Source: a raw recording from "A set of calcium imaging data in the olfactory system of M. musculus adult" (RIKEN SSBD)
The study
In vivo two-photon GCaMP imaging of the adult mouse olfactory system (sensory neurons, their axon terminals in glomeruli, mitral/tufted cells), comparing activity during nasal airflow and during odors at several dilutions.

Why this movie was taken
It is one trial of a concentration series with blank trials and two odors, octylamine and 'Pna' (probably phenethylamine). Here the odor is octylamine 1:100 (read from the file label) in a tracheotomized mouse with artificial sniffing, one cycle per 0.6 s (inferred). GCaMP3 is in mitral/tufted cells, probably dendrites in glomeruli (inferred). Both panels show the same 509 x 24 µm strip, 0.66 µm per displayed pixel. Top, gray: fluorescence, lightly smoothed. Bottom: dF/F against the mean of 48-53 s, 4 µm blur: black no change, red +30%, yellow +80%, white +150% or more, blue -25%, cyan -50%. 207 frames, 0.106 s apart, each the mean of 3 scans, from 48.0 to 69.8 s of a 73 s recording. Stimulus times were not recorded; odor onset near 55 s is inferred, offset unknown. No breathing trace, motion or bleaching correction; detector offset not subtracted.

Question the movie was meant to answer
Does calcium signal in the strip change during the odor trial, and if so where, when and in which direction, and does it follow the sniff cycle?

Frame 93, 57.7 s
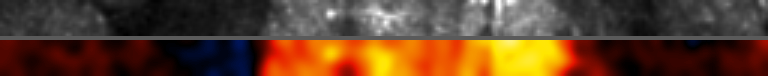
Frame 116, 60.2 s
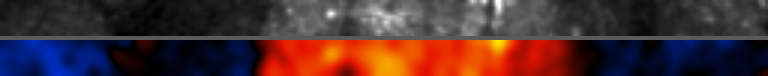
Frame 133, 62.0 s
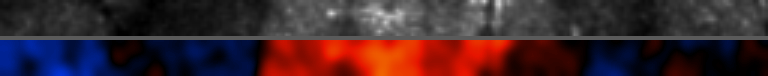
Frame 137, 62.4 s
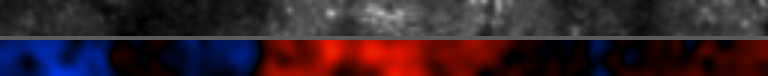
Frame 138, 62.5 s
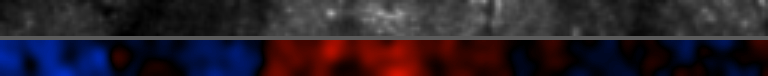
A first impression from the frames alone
One glomerulus switches from odor excitation to suppression and loses its sniff rhythm while its neighbors stay excited. Seen: the tuft is strongly raised at 56.7-57.3 s, near rest by 57.7-57.9 s, below rest at 58.6 s, and about 12% low from 59.5 s. The middle glomeruli are still cresting on every sniff. By the trace measurements in the notes, its 0.6 s ripple almost vanishes, then returns from about 66.4 s. Known: interglomerular and presynaptic inhibition can silence mitral/tufted output. Inference: inhibition or loss of sensory drive overrides direct excitation about 2 s into the odor. The summary says the weaker dilutions keep this tuft excited, which suggests a concentration threshold. Loss of rhythm is harder to explain by focal drift than the lower mean alone.

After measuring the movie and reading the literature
Strong odor briefly excites, then silences, one glomerulus
In one trial in one mouse, a strong dose of an amine odor excited one odor-processing unit for about three sniffs and then pushed it below rest and stopped its sniff rhythm, while other units stayed rhythmic and two weaker doses kept the same unit excited throughout the odor.

First, what is missing: there is one 1:100 trial, one mouse, no sensory-axon imaging, no drugs and no second label. The event is seen; its repeatability and cause are untested.

The event is real in the pixels. In the left-end tuft, octylamine 1:100 evoked three sniff-locked peaks (+83% to +104%, then about +60%). It fell below rest at 58.3 s and stayed about 25% low on the linearised gray panel, roughly half that by the movie's own colours. Its 0.6 s rhythm dropped from about 0.095 to 0.009, against a minimum of 0.082 in the blank. The right-end glomerulus kept its rhythm (0.103) and the middle stayed doubled. By one criterion this clear switch occurs in 1 of 24 region-by-odor-trial pairs and 0 of 6 blank regions. Motion (at most 0.2 µm), bleaching, saturation and averaging of three scans (5% loss of rhythm) do not produce it.

Two corrections. A dim neighbouring glomerulus is also cut short at 1:100, though it fails the strict criterion and is contaminated by scattered light. And at 1:2700 and 1:8100 the left tuft, excited throughout the odor, enters a similar rhythm-free, below-rest state at offset. Concentration seems to bring that state forward.

The reader named inhibition or loss of sensory drive. I lean towards lost drive (about 55%). Odor response and rhythm go together; early peaks are saturated; m2 and m3 are about as active at dilutions where the left tuft stays excited; and it does not rebound when they go quiet.

Evidence against that reading: stronger odor does not adapt every region more. m2 is unchanged and m1 adapts less at 1:100 (late/early 0.70 versus 0.33 and 0.36), so m1 could supply inhibition. m1 and the dim region keep their rhythm after weak odor. Rhythm returns about 5 s after offset in 3 of 3 octylamine trials, but because odor durations match, a clock started at onset fits nearly as well. Dose and trial order are confounded. Inhibition remains about 30% likely.

The nearest paper opened, PMC8059884, already reports stronger adaptation of glutamate input at higher concentration and mitral/tufted suppression with below-baseline glutamate. Lecoq et al. 2009 on peripheral adaptation at high concentration was not open. PMC11908152 favours bulb inhibition. What may be left as new is the lost sniff rhythm, lasting about 5 s past the odor, beside a rhythmic neighbour. The probable source (Iwata et al. 2017) could not be opened and may plot this trial. The deciding test is repeated, interleaved 1:100 trials with sensory axons imaged in the same glomerulus.

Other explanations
1. Inhibition in the bulb overriding excitation (the reader's reading), about 30%. For: suppression rises with overall excitation and non-monotonic M/T responses are common (PMC11908152); delayed onset fits; m1 stays more excited at 1:100 late in the odor (+73% versus +31%, +38%), so it could be a source. Blocking bulb circuitry reduces slow adaptation (PMC8578712). Against a simple version from visible neighbours: m2 and m3 are about as active at the weaker dilutions, and there is no release when neighbours go quiet (left -0.225 before, -0.235 after). Sources outside the strip or slow inhibition are not excluded.
2. Depolarisation block or afterhyperpolarisation of M/T cells, about 10%. For: follows strong activation. Against: block should hold calcium high, not below rest; early peaks are not larger than at weak dilutions.
3. Focus, motion, bleaching, scattered light or frame averaging, under 3%: registration, blank, recovering rhythm, rhythmic neighbours and 5% averaging loss speak against it. Without a second channel, a local tissue change cannot be fully ruled out.
4. Delivery or trial-order effect, about 2%: 1:100 has the lowest file number of the odor trials seen, so dose and order are confounded. Middle regions remained driven and rhythm was normal before odor.

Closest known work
Nearest opened: PMC8059884. Glutamate input to mouse M/T tufts goes from steady sniff-locked transients to strongly adapting ones over a 10-fold concentration rise; 3.5% of pairs are biphasic; M/T suppression often accompanies glutamate falling below baseline. Same: concentration-dependent adaptation, excitation then suppression. Left as possibly new: loss of the sniff rhythm in the suppressed glomerulus, lasting about 5 s past the odor, beside rhythmic neighbours (not found in the passages read).
PMC6666444 (Lecoq et al. 2009, 'Peripheral adaptation codes for high odor concentration in glomeruli'; tried, not open): summarised in PMC4585128 as fast, peripherally mediated adaptation at high concentration in anesthetized rats. Possibly nearer still.
PMC4585128 (opened): M/T glomerular habituation after 30 s odor attributed to reduced peripheral input. Differs: later test pulses, moderate concentration.
PMC11908152 (opened): nearly half of M/T glomeruli are non-monotonic, attributed to bulb inhibition. Differs: awake, and the drop is said not to be rapid adaptation.
PMC8578712 (opened): blocking postsynaptic glutamate receptors reduces slow adaptation.
PMC12236928 (opened): later-activated glomeruli inhibited within a sniff. PMC4672005 (opened): M/T adaptation mimics lower concentration. PMC13116878 (opened): airflow-evoked sensory firing contributes to basal activity. PMC3610170 (opened): M/T glomerular dynamics in anesthetized and awake mice; background only.

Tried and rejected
Focus or motion, bleaching (blank flat), frame averaging or repeats, loss of sniffing or delivery, mixed sub-bands. Simple lateral inhibition from visible neighbours: no matching dose relation in m2 and m3, no release at offset. Rule that every driven region loses rhythm: fails for m1 and the dim region at weak dilutions; m3 has too little baseline rhythm to test. Rule that higher concentration adapts all regions more: fails for m1 and m2. My earlier claim that recovery timing shows maintenance by the odor: withdrawn, since onset and offset cannot be separated. Literature search ran out before depolarization block could be searched fully.

